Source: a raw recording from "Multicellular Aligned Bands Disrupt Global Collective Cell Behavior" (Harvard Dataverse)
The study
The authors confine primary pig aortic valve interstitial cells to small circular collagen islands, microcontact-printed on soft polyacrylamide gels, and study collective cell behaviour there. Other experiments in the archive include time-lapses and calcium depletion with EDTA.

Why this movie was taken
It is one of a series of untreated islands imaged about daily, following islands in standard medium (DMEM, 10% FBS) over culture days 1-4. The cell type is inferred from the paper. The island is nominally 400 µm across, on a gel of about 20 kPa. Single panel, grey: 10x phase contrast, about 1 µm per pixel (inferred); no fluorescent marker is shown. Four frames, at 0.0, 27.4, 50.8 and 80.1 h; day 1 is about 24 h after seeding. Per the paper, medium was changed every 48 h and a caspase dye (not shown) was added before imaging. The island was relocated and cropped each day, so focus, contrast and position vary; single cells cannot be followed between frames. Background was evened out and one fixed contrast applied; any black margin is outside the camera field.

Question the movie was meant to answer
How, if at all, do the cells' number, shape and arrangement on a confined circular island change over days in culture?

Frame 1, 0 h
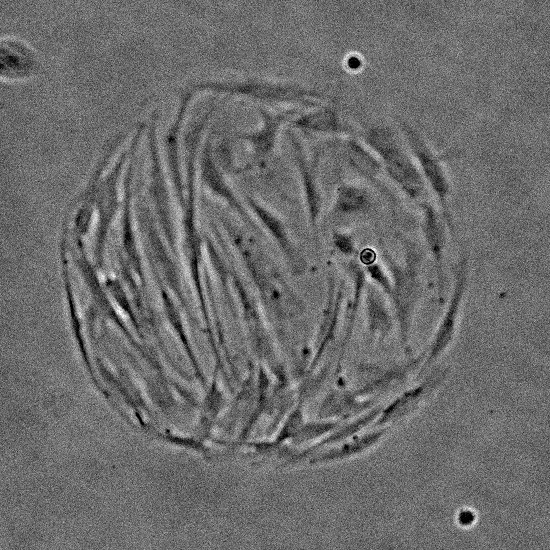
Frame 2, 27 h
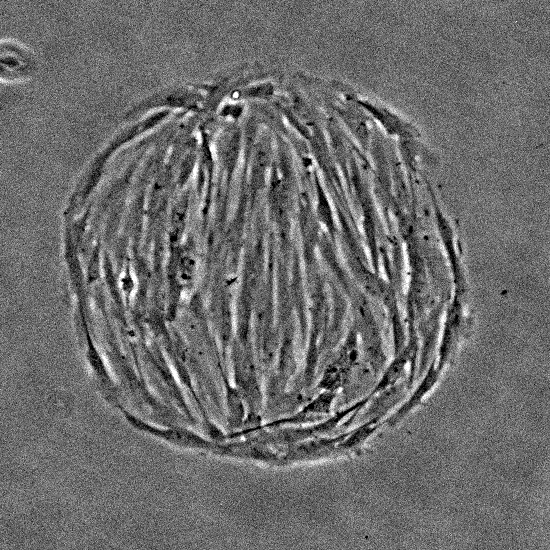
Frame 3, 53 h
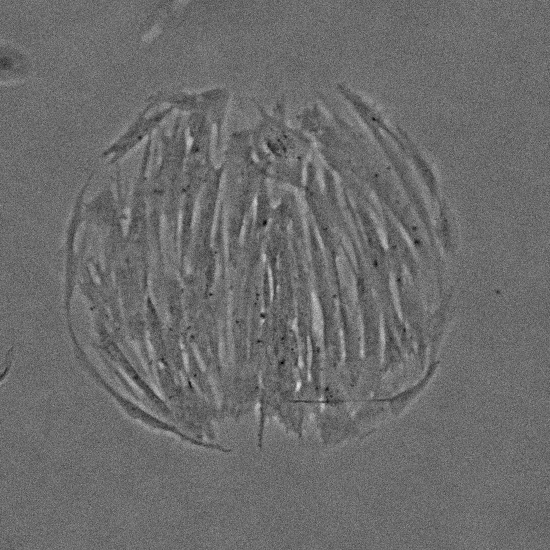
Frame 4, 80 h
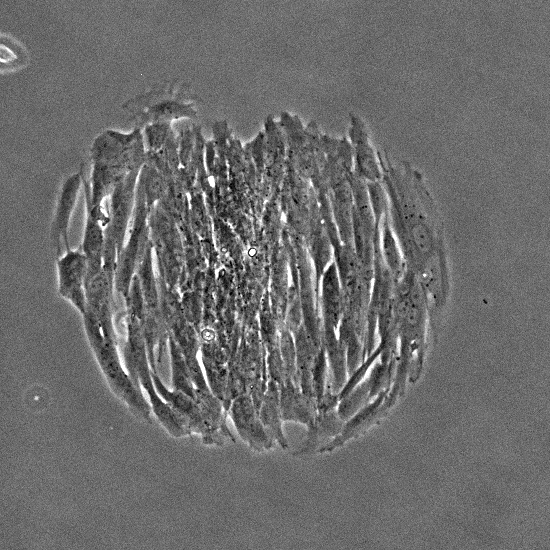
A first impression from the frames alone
The sheet opens at both poles of its alignment axis, then the poles take opposite courses. At about 51 h the circumferential rim band is broken at both poles, with ragged cell ends stopping short of the former edge, while curved rim cells persist along the flanks. By 80 h one pole is mostly refilled and the other has widened into a blunt, serrated front. The notes report open poles in three sister islands too, so the weak place seems to follow the alignment. A likely reading is that cells pulling in parallel load their end adhesions and the rim band at the poles. Failure and repair would then compete, with a wide gap running away and a small one healing. Low contrast at 51 h may exaggerate the first gap, but the 80 h front is sharp. Confinement is usually treated as a fixed boundary condition, so a tissue that orders itself and then breaks its own boundary at a predictable place is worth following.

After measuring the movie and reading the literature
Aligned cell islands come loose at their ends
In four of four small round patches of crowded valve cells, the patch edge pulled back at both ends of the shared cell direction by the third day more than at the sides, and after that each end healed or tore further with no consistent rule.

What cannot be tested comes first: these files hold no force, adhesion or membrane signal and no unaligned control island, so the cause is inferred.

Valve interstitial cells on this round collagen island form one near-vertical aligned sheet by 27 h (axis 91 deg, order 0.90), closed at top and bottom by a rim of tangential cells. At 51 h the rim is missing at both ends of the cell axis and ragged tips stop short of the old edge, while curved cells still bound the flanks. Mean retreat against the 27 h outline is 21.6 px at the poles and 8.3 px at the flanks, against 1.9 and 3.6 px a day earlier. Low contrast does not produce this: frame 2 degraded to the same contrast stays nearly closed, and the lower gap looks like bare gel. The upper gap is slightly rougher, so thin material may remain.

The opening repeats: in 4 of 4 islands poles retreat more than flanks at 51 h, and 8 of 8 poles do so at the low threshold, two of them weakly or depending on the fit. Rotating each island's axis at random gives p=0.57 at 27 h and 0.001 at 51 h, and no single island carries the 51 h result. No island is significant alone, and the 80 h result weakens without island 27-1 (p 0.034-0.081). Since all were imaged at nearly the same times, a shared medium-change or handling trigger remains possible.

The second half of the claim holds in 1 of 4 islands. Here the top retreats further and the bottom partly refills in every fit, but the amount changes greatly with registration. In 27-1 both ends deepen, in 21-2 both partly refill, in 12-2 the sign depends on the fit. The rule that wide gaps grow and small gaps heal is contradicted: the gaps here started about equal.

The best explanation is that parallel contractile cells load the adhesions at their ends until these let go. Place, ragged tips and the tethered cells of 27-1 fit. Loss or turning of the bridging rim cells is the main rival.

The paper could not be opened; its record names bands and traction with banding, and I recall, unverified, an abstract reporting enhanced traction at band endpoints even to detachment. The nearest paper opened, on confined fibroblasts, shows retraction to the centre on soft substrates; against it the location at the axis ends is what is left. Given the recalled abstract, this is probably the authors' own finding, so the score is low.

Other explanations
1) The few rim cells bridging the poles die or turn into the band, without tearing: fits the missing rim in frame 3, not the deep concave front of 27-1; cannot be separated with daily frames. About 15%, and may act together with the best explanation. 2) Medium change or handling between 27 and 51 h as trigger: all four islands open in this interval, so possible (about 20% as trigger); as sole cause about 4%, because it does not predict the axis ends. 3) Printing flaw or lost collagen: poles were covered at 27 h and some are partly re-covered at 80 h; about 3%. 4) Low contrast or thin cells in frame 3: about 3% as full explanation; frame-4 gaps are sharp, but a thin film at the top pole in frame 3 is not excluded. 5) The reader's rule that a wide gap runs away and a small one heals: contradicted. The main island's two gaps started about equal (22.2/21.0 px), as did those of 27-1 (23.8/23.6), where both then grew; both gaps of 21-2 shrank.

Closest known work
Nearest opened: PMC8478414. Same: fibroblasts confined on circular printed patterns; the layer retracts to the centre on soft substrates, compared there with active dewetting. Differs: in the passages read, radial alignment at the whole boundary and no failure at two poles of one shared axis. Left as new against it: retreat located at the axis ends. Also opened: PMC13274700, aligned fibroblast sheets contract more along the director when released, and can peel from the edges spontaneously or after medium change; differs in large, mostly scalpel-released sheets on PDMS. Abstract only: PMC13469578, a model of holes inside monolayers at nematic defects. Not openable: source paper PMC10334361, whose abstract as recalled already states detachment at band endpoints.

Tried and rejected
Debris registration between frames 3 and 4: the two marks disagree (left about +3,-8 px; right -12,+10 px), not used. Hull solidity: blind to a flat front. Contrast-degradation control: usable with frame 2 of main, 27-1 and 21-2 (pole/flank 9.1/6.7, 9.4/5.4, 6.3/8.0 px); segmentation failed for 12-2 (above 140 px at the poles), so that island has no such control. Frame-4 axes of 27-1 (121) and 12-2 (161) look biased by bright fronts and shading; replaced by frame-3 axes in one version, with both versions reported. Rotation test at threshold 10: crashed, no result. Processing: division by a smoothed background and per-crop display could change visibility but keep each island's pole and flank alike; no time averaging or projection is involved. Daily sampling and separate cropping can create or hide the apparent opposite courses, since a shift along the axis trades one gap for the other.

